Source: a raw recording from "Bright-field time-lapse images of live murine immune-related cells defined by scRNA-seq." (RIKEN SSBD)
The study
The depositors filmed single live mouse cells in bright field, isolated each with an automated cell picker, and profiled it by single-cell RNA sequencing, which gave the cell its type. One set covers three cell lines (T cell, leukemia, hematopoietic progenitor); the other covers primary peripheral blood mononuclear cells (CD4+ T, CD8+ T and B cells).

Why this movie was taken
It is one of many in the primary blood set, made to pair live images with a sequencing-defined type; it was not chosen for any event. It shows one primary CD8+ T cell. No treatment, stimulus or control is recorded; medium, temperature and substrate are unknown. Greyscale transmitted light, Nikon Ti2-E, 20x objective, one focal plane; brightness is optical contrast and depends on focus, not a reporter. 30 frames, 1 min apart, 0 to 29 min. The field is 32 x 32 µm, enlarged 4x (bicubic) to 0.08 µm per pixel from 0.32 µm, with fixed contrast and no frames dropped or averaged. The crop appears re-centred on the cell (inferred), so travel across the dish cannot be read. Any other cell in view is of unknown type.

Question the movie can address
What do the cell's outline, shape and optical texture do over 29 min, if anything?

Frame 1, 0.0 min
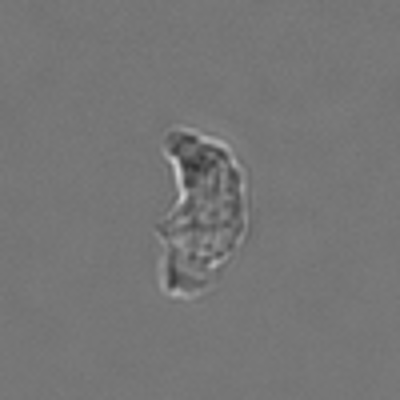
This is a single primary mouse CD8+ T cell, a small lymphocyte whose nucleus fills most of its volume and leaves only a thin rim of cytoplasm. Beneath its membrane lies an actin-myosin cortex. In lymphocytes generally, a rounded cell breaks symmetry when actin polymerisation pushes out protrusions at one end while myosin contracts the other into a uropod, giving the amoeboid crawling used to scan for antigen. With no stimulus recorded, the movie asks whether this cell's outline and texture change over half an hour; because the crop seems to follow the cell, any travel would show only as faint background slipping past it.

The cell is already far from the resting sphere. It is bent into a crescent about 14 µm long and 5–7 µm wide, with a smooth convex flank and an indented opposite side bearing a small pointed projection. One end tapers to a blunt, dense tip; the other extends a smoother lobe, poor in granules, that is probably an actin-rich protrusion. The grainy middle probably holds the nucleus and organelles, though bright field cannot separate them. This shape fits a polarised, motile cell, but a stressed or collapsing cell could also look irregular. One frame cannot give front from rear; whether the lobes remodel will help decide.

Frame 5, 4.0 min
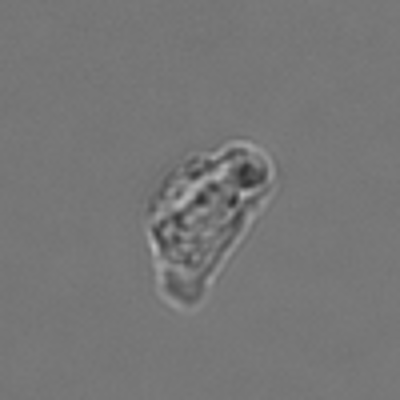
The T cell is rebuilding its shape within single minutes, so its cortex is active; this weakens the earlier idea of a passive collapse. By 1 min it has pulled its crescent into a nearly round body about 7 µm across, with a smooth, granule-free lobe along one flank. At 2 min a broad, faint sheet extends from another side, probably a thin lamellipodium pushed out by branched actin, though a pressure-driven bleb would also exclude granules.

At 3 min a tight waist separates the grainy body from a rounded knob about 4 µm wide. Myosin contraction of the cortex probably makes this waist, perhaps squeezing the nucleus, which bright field cannot resolve. Division is unlikely, since by 4 min the two parts again share one elongated outline about 15 µm long, with the knob at one end and a smooth lobe at the other. Protrusions in several directions suggest that the cell has no stable front yet.

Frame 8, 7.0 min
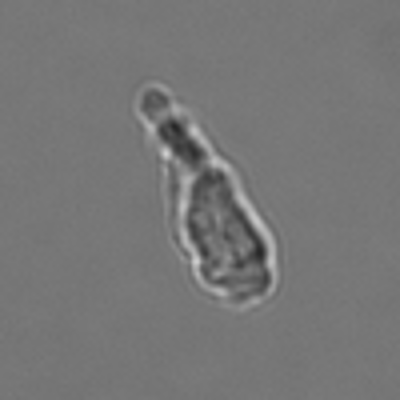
The T cell is concentrating its volume at one end and drawing the other into a narrow stalk, which fits the hand-mirror shape of a crawling lymphocyte. The granule-free lobe from 4 min seems to persist and enlarge at 5 min, while the granular contents bunch in a round mass behind it. By 6 min the cell is bent and a thin arm extends from the granular end; by 7 min it has straightened to about 19 µm, with a body 6 µm wide and a stalk about 3 µm wide.

The faint background slips past the cell toward the stalk, so the cell has moved roughly 26 µm in these three minutes with the lobed, broad end leading and the stalk trailing. This makes the stalk a likely uropod rather than a new protrusion, although a cell carried by the medium could also drag a tail. The grainy texture now fills most of the broad end, so cytoplasm, and probably the nucleus, has flowed into the former lobe, probably driven by myosin contraction at the rear. A thin membrane fold still runs along one flank, but the earlier lack of a stable front may be giving way to one axis.

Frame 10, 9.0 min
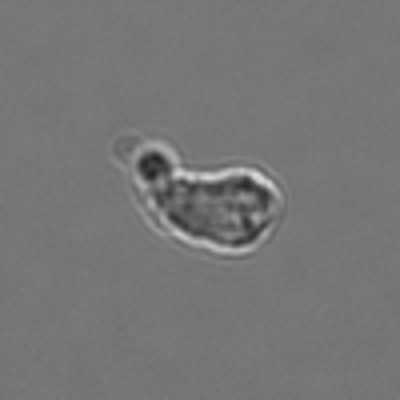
The T cell is retracting its rear and apparently steering its broad end in a new direction, which favours reading the stalk as a uropod rather than a new protrusion. By 8 min the stalk has bent and shortened, while a small dense projection, about 2 µm long, pushes out from one corner of the opposite end. By 9 min the body has swung roughly 45° toward that side. The projection is no longer distinct, so it has probably been either absorbed into an advancing front or withdrawn.

The whole cell has shortened from about 19 to 14 µm, and the stalk is now a compact, dense knob joined to the grainy body. Myosin contraction probably gathers this tail and pushes cytoplasm forward. A pale, rounded remnant persists beyond the knob, perhaps thin membrane or a bleb still tethered or lifted out of focus. Despite the turn, the knob has stayed at one end, so the front appears more changeable than the rear.

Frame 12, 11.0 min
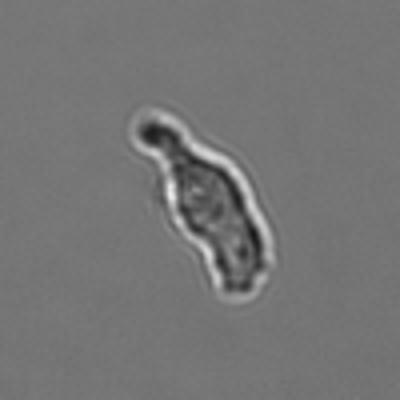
The T cell keeps its tail as a stable rear while its opposite end spreads and then narrows, swinging back nearly to the axis it held at 8 min, which strengthens the view that the front is more changeable than the rear. By 10 min this end has fanned out to about 7 µm with an uneven edge, probably because actin is pushing at several sites at once. By 11 min it has narrowed to about 4 µm and the whole cell is about 16 µm long, its axis turned roughly 30–35° since 9 min and within about 10° of its earlier line, so most of the swing seen at 9 min has been undone. One protruding side has probably outcompeted the other, although lateral cortical squeezing could also narrow the front.

The knob becomes two dense beads at 10 min, then a single bent tip on a short neck, suggesting that organelles shift within the uropod as myosin contracts it. The pale remnant behind it is gone by 11 min, perhaps reabsorbed, though shedding or defocus is possible. The flank fold has also largely disappeared, fitting membrane being drawn back into the cell.

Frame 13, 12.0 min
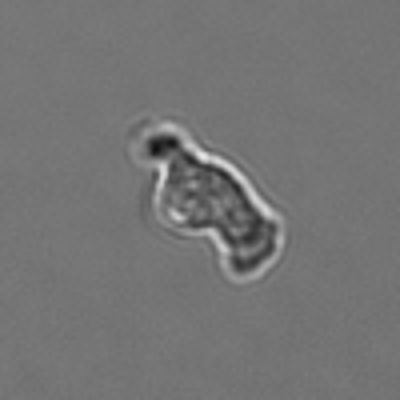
The T cell is shortening along its axis while its front spreads again, so the narrowing at 11 min was a passing phase and not a lasting win for one protruding side. The cell has gone from about 16 to 13 µm long, and its front has widened to about 5 µm. The front now has a blunt, granule-poor margin, set off from the grainy interior by a curved band. This is probably a new actin-rich lamella or a ruffle folded back, though a bleb could also exclude granules.

Behind it, one flank bulges out to about 6–7 µm wide while the opposite flank stays smooth, leaving an indentation between bulge and front. Contraction from the rear has probably pushed cytoplasm, and perhaps the nucleus, sideways into a softer stretch of cortex. The dense uropod knob persists, now tucked closer to the body as its neck shortens. A faint outline reappears beyond it, so the pale remnant may have been out of focus at 11 min rather than reabsorbed.

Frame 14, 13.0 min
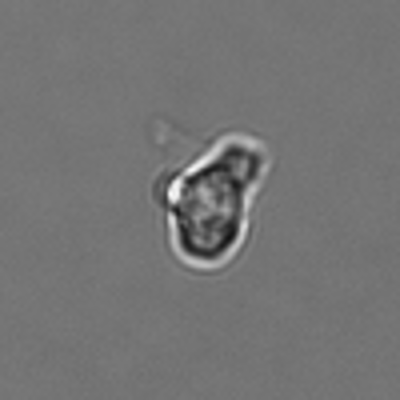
The T cell has pulled itself into a compact body and lost its distinct rear knob, so the polarity that lasted from about 7 to 12 min is weakening or being rebuilt. In one minute it has shortened from about 13 to 10 µm. The flank bulge and blunt front are gone, and the grainy contents sit in an oval about 5–6 µm wide with a smooth, rounded end. Cortical myosin contraction has probably outpaced protrusion and drawn both ends in.

A rounded lobe about 3 µm wide, with a clearer centre, now juts from one end, roughly 55–60° or more off the former axis. It could be a remodelled uropod, the old front swung round, or a new bleb. On the flank that trails as the cell moves, a very bright spot is capped by a small dark bulge, the reverse of the edge contrast elsewhere. The uropod has probably been drawn in there and tilted out of focus, although a bleb or membrane fold could look the same.

A faint thread runs from near the lobe toward a pale patch outside the cell. The cell moved nearly 7 µm in this minute, yet the patch still lies close to it, so it is more likely membrane still tethered to the cell than a remnant left stuck to the dish.

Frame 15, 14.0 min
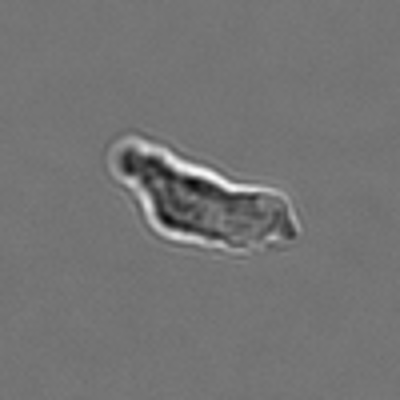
The T cell has re-extended close to the axis it held at 12 min, again with two unlike ends, so the compaction at 13 min was a brief interruption and not a lasting loss of polarity. In one minute it lengthens from about 10 to 16 µm. Its axis lies nearly at right angles to the compact shape at 13 min, but only about 20–35° from that of 12 min. One end narrows to a dense knob about 2 µm wide, probably a uropod. The other broadens into a fainter, less grainy region with an uneven margin and a dark, pointed corner, probably a thin lamella with a ruffle or fold, pushed out by actin.

The knob lies on the trailing side, where the bright spot, small bulge and pale patch were, none of which is now distinct. The old uropod may therefore have been drawn in and tilted at 13 min, and the lobe at 13 min was probably a passing side protrusion, though a minute's gap prevents tracing either end. The granular contents have stretched along the cell, so its interior, probably including the nucleus, deforms with the cortex.

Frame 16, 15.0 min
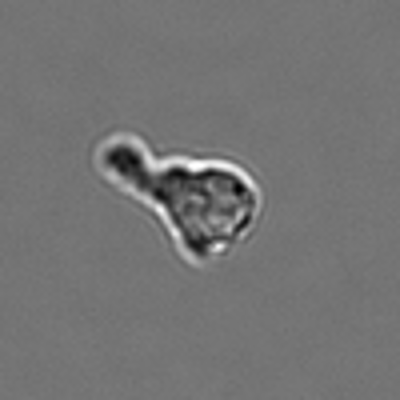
The T cell has kept the axis it set at 14 min and sharpened it into a hand-mirror shape like that at 7 min, which supports reading the dense knob as a uropod. The knob has grown to nearly 3 µm wide and now sits on a distinct neck. Myosin contraction probably squeezes the cortex at this neck and drives granular contents, perhaps with the nucleus, into the main body. The knob's broad, soft halo suggests it is lifted above the focal plane, as uropods often are in crawling lymphocytes.

The opposite end has given up its extension: the cell shortens from about 16 to 13 µm while its body widens to about 7 µm. Coarse granular texture now reaches close to the rounded margin, so the thin lamella has either retracted or filled with cytoplasm. A dense corner with a small notch beside it has appeared on one flank, perhaps a ruffle or the start of a new protrusion. The front is again less stable than the rear.

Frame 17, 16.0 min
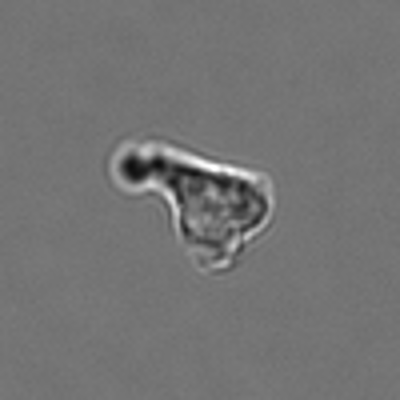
The T cell is opening a new protrusion on its flank while holding its dense knob as the rear, so the corner and notch seen at 15 min probably marked the start of a new front. A thin, scalloped flap about 4 µm wide and 2 µm deep now extends there, nearly free of granules and set off from the grainy interior by a dark band. Its low contrast and folded edge favour an actin-driven lamella or ruffle over a smooth, pressure-driven bleb, though one frame cannot exclude a bleb. A second, fainter margin at the body's far corner suggests competing protrusion sites.

The opposite flank has straightened from a bulging outline, probably as the cortex came under tension. The uropod has narrowed to just over 2 µm, with a smaller dense bead in its shortened neck, and has swung about 40° relative to the body. Myosin contraction probably gathers organelles there, while the front again changes direction more readily than the rear.

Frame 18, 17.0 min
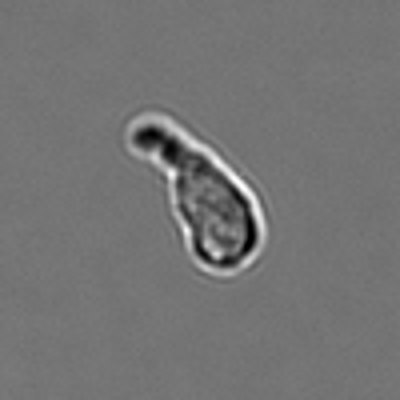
The T cell has swung its body toward the side where the flap opened at 16 min, which supports reading that flap as the start of a new front. The body has rotated roughly 35–40° and slimmed from about 7 to 5 µm across, while the second, fainter margin at the far corner has gone. One protrusion site has probably won, and cytoplasm, perhaps with the nucleus, has flowed toward it. The cell's path has not followed: it still moves about 10 µm in the minute on an unchanged heading, so this is a change of shape and not yet a turn.

The thin flap itself is no longer visible: the leading end is now a smooth dome with a thick dark rim and grainy contents close behind. The lamella has probably filled with cytoplasm, though it could have retracted as cortical tension rounded the end; a small focus shift could also darken the rim. A clear spot just inside the tip may be a vesicle or leftover fold.

The uropod keeps its place at the rear, but its knob has elongated and the bead in its neck has become denser, so organelles are probably still being gathered there. The whole cell again has one clear axis, about 13 µm long.

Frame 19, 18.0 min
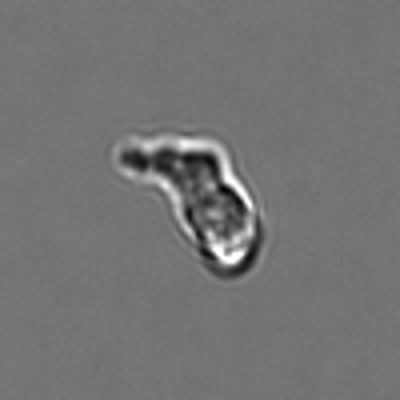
The T cell keeps its leading direction while its rear half bends, reversing the usual pattern in which the front turned more readily. The uropod swings about 30° relative to the body. A squared shoulder appears on the outer side of the bend, and a notch indents the flank just ahead of it, narrowing the body to about 4 µm. Myosin probably tightens the cortex there, pushing cytoplasm, and perhaps the nucleus, into the grainy oval ahead.

The front now carries a pale, granule-poor cap about 2 µm deep, bounded by a broad, soft margin. It is probably a new actin-rich protrusion, although a bleb would look similar and the reversed edge contrast could mean that this end has tilted out of focus. The clear spot seen at 17 min may have been its start.

Behind, the tail knob has shrunk while the neck bead has grown, so material has probably shifted forward through the uropod.

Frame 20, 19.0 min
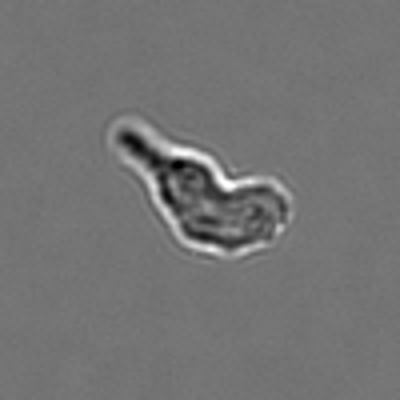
The T cell has redirected its front by about 60°, bending toward the flank that was notched at 18 min. That notch is now a deep cleft between the rear body and a rounded leading lobe about 5 µm wide. Actin has probably pushed the lobe out on this side while cortical myosin held the cleft, although the old front could simply have swung round. A blunt corner on the opposite flank may mark where the old front was.

The pale cap has gone and the leading edge has an ordinary sharp rim, so the cap read as a protrusion at 18 min was more likely an end tilted out of focus. Grainy texture runs through the cleft into the lobe, showing that cytoplasm, perhaps with the nucleus, has followed the turn.

The uropod has straightened into a dense rod about 4 µm long, its two beads largely merged, with one dark spot left at its base. Its contents have probably been squeezed together as it narrowed, and the rear has again outlasted the front.

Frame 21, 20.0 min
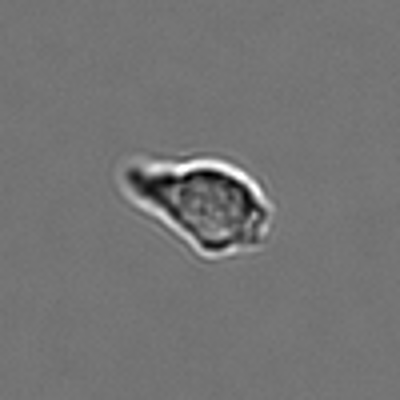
The T cell straightens the bend made at 19 min, drawing itself into one compact unit behind a new thin front. The deep cleft has gone, replaced by a smooth convex flank, and the cell has shortened from about 15 to 12–13 µm. Its heading has barely veered during this reshaping, so the bent front seen a minute ago has not steered it far. Myosin contraction has probably brought the rear contents forward until the two halves merged, although a relaxing cleft would also let the body round up.

The grainy contents now form a rounded mass about 5 µm across, the size expected of a lymphocyte nucleus, though bright field cannot confirm that. Ahead of it, a granule-poor sheet about 2 µm deep and 3–4 µm wide has appeared, with a faint, folded margin. This favours an actin-rich lamella or ruffle over a smooth bleb.

The uropod has lost its rod shape and become a dense wedge with a bent tip, broadening into the body. Its base has probably been pulled into the body, while the same end remains the rear.

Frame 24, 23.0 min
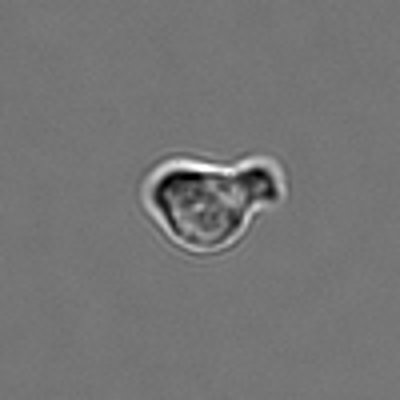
The T cell dismantles its long-lived rear without changing course, so the stable uropod of 14–20 min no longer holds, but a reversal of travel has not followed. At 21 min a dense hooked knob still marks that end, while the front has filled with grainy cytoplasm up to a faint pointed margin. By 22 min the knob has merged into the body, leaving a blunt wedge about 9–10 µm long with a broad, flattened face opposite. Myosin contraction has probably drawn in the uropod, though loss of adhesion there could do the same.

By 23 min the former rear is smoothly rounded, and a dense knob 2–3 µm wide juts from the former front, behind a shallow notch. The background slipping past shows the cell still advancing on nearly the same heading, slowing from about 15 to 9 µm per minute. The knob therefore sits toward the leading side, roughly 130° away from where a trailing uropod would lie. Its density and neck resemble the earlier uropods, so internal polarity could have flipped while the cell was still carried along. It could instead be a young protrusion that granules have entered, or the whole cell may have swung round between frames. Which end spreads next should help decide.

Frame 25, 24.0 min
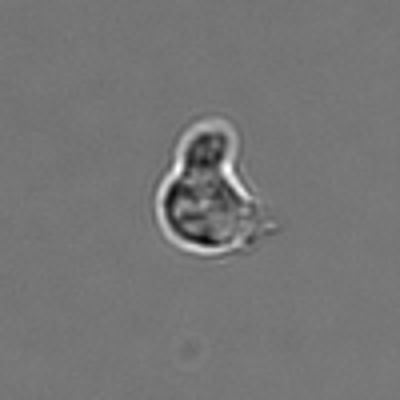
The T cell is putting out a new thin protrusion on the side toward which it is moving, while the dense knob swings away from that side; this favours reading the knob as a uropod on its way to the rear. The sheet reaches 2–3 µm beyond the grainy body, with a ragged, folded margin and a fine streak ahead of it. That texture suggests an actin-rich lamella with ruffles or a small spike, more than a smooth bleb, though retraction fibres could look similar.

The knob now lies about 65–70° from its earlier direction, is 3–3.5 µm wide and meets the 7 µm body at a pinched waist. Myosin probably tightens this waist and squeezes contents into the rounded body, perhaps with the nucleus. The knob's soft, broad halo suggests it is lifted off the focal plane.

The sheet points within about 15° of the cell's path, but the knob is still some 65° short of trailing directly behind, so front and rear are not yet aligned. Because the path has not reversed, a rotation of the cell body explains the moving knob at least as well as a true repolarisation. The 23 min knob could instead have flattened into the sheet while a new knob formed elsewhere.

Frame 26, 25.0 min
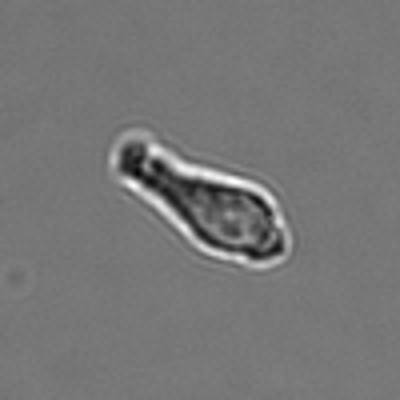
The T cell has aligned its front and rear, stretching into a hand-mirror shape with the knob opposite the end that the thin sheet was facing. In one minute it lengthens from about 10 to 15–16 µm and its body slims from 7 to about 5 µm. The knob swings roughly 60° further in the same sense as a minute ago and now trails directly behind the body, which strengthens its reading as a uropod. Myosin has probably squeezed the pinched waist into a longer neck, where the dense beads suggest gathered organelles, and pushed cytoplasm, perhaps with the nucleus, forward.

The ragged sheet has probably filled with cytoplasm, since grainy contents now reach close to the leading tip. A dark corner with a curved band there may be a remaining ruffle or fold.

A faint out-of-focus particle shifts about 15 µm rearward relative to the cell, and the faint background shifts by exactly the same amount, so the particle is stationary and the cell itself moved about 15 µm, broad end first. Activated human T cells on ICAM-1 average about 5 µm/min with much faster bursts (PMC3428288), so crawling could account for it, but a loosely attached cell carried by the medium would look the same.

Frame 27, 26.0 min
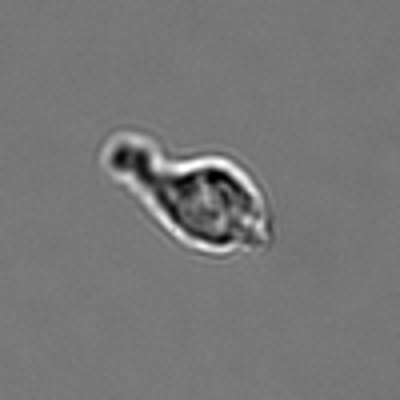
The T cell keeps the axis it set at 25 min and pushes out a new thin front, with the uropod still trailing, so this polarity has outlasted the unaligned state at 24 min. The leading tip has lost its dense rim and become a pale, ragged sheet about 2–3 µm deep, with clear spots and a faint margin. This is probably an actin-rich lamella with folds or ruffles, perhaps growing from the dark corner seen a minute ago, though small blebs could look similar.

Behind it, the grainy body has widened from about 5 to 6–6.5 µm while the cell shortens slightly, to 14–15 µm. One flank now pinches in sharply where the neck begins. Myosin has probably tightened the cortex there and driven cytoplasm forward, perhaps with the nucleus, which might be the rounded mass bounded by a curved dark band. The uropod has bent, with one dense bead at its tip and another region in its neck, so its organelles have probably shifted again.

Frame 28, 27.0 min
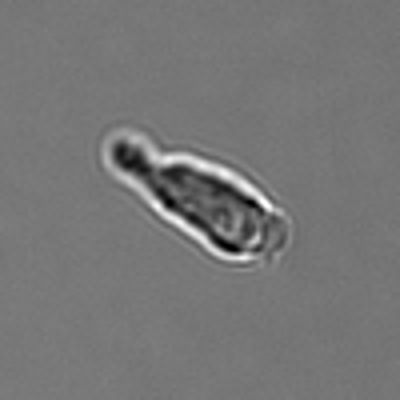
The T cell keeps its axis for a third minute and extends along it, so the polarity regained at 25 min is holding. It lengthens from about 14–15 to 15–16 µm while its body slims from 6–6.5 to about 5 µm. Tension along both flanks has probably squeezed the interior into a cylinder. The rounded mass seen at 26 min is no longer distinct; if it was the nucleus, it has probably stretched or shifted with the cytoplasm.

The ragged front is now a more even, granule-free cap about 2 µm deep and 4 µm wide, with a curved band separating it from the grainy contents. Its low contrast and a small frayed corner still favour an actin-rich lamella. However, its rounder margin makes a bleb, with old cortex left at its base, harder to exclude.

The uropod has straightened and its two dense regions have largely merged, with the flank notch now close behind the knob. Its neck has probably been drawn into the body as myosin contracted the rear.

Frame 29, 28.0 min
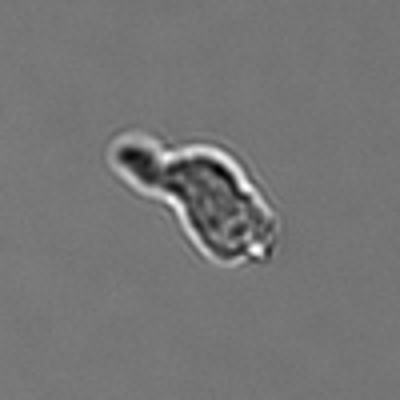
The T cell keeps its front and rear for a fourth minute but starts to bend between them, so the polarity regained at 25 min tolerates a small change of direction. The body swings about 15° while the uropod barely turns. The cell shortens by about 1 µm, to 14–15 µm, and its body thickens slightly. Both flanks now curve in behind the body, where only one was notched before. Myosin has probably tightened a more complete ring of cortex there, holding the uropod's dense contents apart while pushing cytoplasm, perhaps with the nucleus, forward.

The even front cap has broken into a ragged, folded margin with a dense corner beside a small refractile spot. This favours an actin-rich lamella with ruffles over the single smooth bleb that was harder to exclude at 27 min, although a collapsing bleb can also wrinkle. The spot may be a curled fold or a vesicle; whether that corner becomes the next front is not yet clear.

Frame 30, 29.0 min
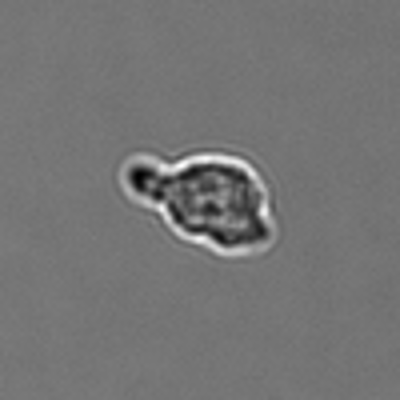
The T cell ends the movie shortening and broadening behind the same rear, so the polarity regained at 25 min lasts a fifth minute while the front is remodelled again. The cell draws in from about 14–15 to 12–13 µm, and its body widens from about 5 to 6 µm. The ragged margin and refractile spot are gone, and grainy contents now reach close to a smoother edge, so the lamella has probably retracted or filled with cytoplasm. A dense, blunt lobe about 2–3 µm wide remains at one corner, probably grown from the corner seen at 28 min; it may be a young front or a contracting remnant.

The uropod has shortened from a rod to a compact knob with a smaller bead in its neck, as myosin probably pulls its base forward.

Over 29 min the cell changed outline almost every minute without settling into a sphere, and it travelled about 280 µm on a nearly straight path, usually with the knob behind. The shape changes fit a live, polarised T cell that keeps remodelling its front and occasionally rebuilds its rear. The straightness of the path, however, means that most front remodelling did not steer it, and part of the travel may be passive drift.

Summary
This CD8+ T cell behaves as a self-polarising amoeboid cell. From other work, actin polymerisation pushes out a lymphocyte's front while myosin contracts its rear into a uropod; neither protein is labelled here. The cell began as a bent crescent (0 min), then put out lobes and a thin sheet in several directions (1–4 min) before forming a hand-mirror shape with a narrow stalk (7 min). A dense rear knob persisted to 12 min while the front spread, narrowed and swung. The cell compacted at 13 min, and a knob was again distinct on the same side from 14 to 21 min as the front was repeatedly reshaped. That rear merged into the body at 22 min. A knob reappeared on the leading side at 23 min, lay across the axis at 24 min and trailed again from 25 to 29 min. The cell's heading did not reverse meanwhile, so a body rotation is as likely as a polarity reversal. Grainy contents repeatedly filled granule-poor protrusions, so the interior, probably including the nucleus, deformed with the cortex.

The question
The movie answers this clearly for outline and shape, but only partly for texture. The outline changed almost every minute: crescent (0 min), elongated with an indented flank (12 min), smooth hand-mirror (17 min), pinched body with a ragged side sheet (24 min) and compact body with a knob (29 min). Overall length ranged from about 9 to 19 µm, and the cell never settled into a lasting sphere. Texture shifted between granule-poor margins (12, 24 min) and grainy contents close to the edge (17, 29 min), with dense material usually in the knob. Overall contrast roughly doubled between the first few minutes and 15 min, so focus or height above the dish contributes, and organelles cannot be identified. Although the crop follows the cell, the background slipping past shows it moving 6–15 µm each minute, about 280 µm in all on a nearly straight path. Crawling and passive drift cannot be separated, and one-minute gaps leave the 22–25 min sequence ambiguous.

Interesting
1. The knob trails the path, while front changes hardly steer it. In the minutes with a distinct knob at 7–12, 14–21 and 25–29 min, it lay within about 15° of directly behind the cell's movement, except for about 26° at 11 min. After 13 min the heading stayed within about 20°, although the front end bent by up to 60°. This supports the knob as the rear; in other work, T cells that cannot keep a stable uropod turn frequently (PMC2808253). Moderately sure that the knob trails, unsure that the cell propels itself: another CD8+ T cell in this dataset kept moving about 9 µm/min on a similar heading after rounding up, and a spherical CD4+ T cell moved about 7 µm/min. Test: track inert beads beside the cell, on ICAM-1 and on a non-adhesive surface, with and without a ROCK inhibitor.

2. Compaction erases the knob but not the axis. The cell shortened to about 10 µm at 13 and 22 min. The knob then returned on the trailing side, after one and three minutes, with the long axis only about 10–35° from its earlier line. A lasting cue, such as adhesion, microtubule position or drag from flow, might restore the old rear. Low to moderate confidence, with two events and possible whole-cell rotation. Test: fast 3D imaging with uropod markers such as CD44 or phosphorylated ERM, plus adhesion and centrosome imaging.

3. Dense beads shift within the uropod. One or two beads appear in the knob and neck (17, 29 min) and seem to merge or move. They could be organelles such as lysosomes or mitochondria, which gather in T cell uropods in other work (PMC8184920, PMC9820519), or only membrane folds or focus effects. Low confidence. Test: label mitochondria, lysosomes, centrosome and membrane together.

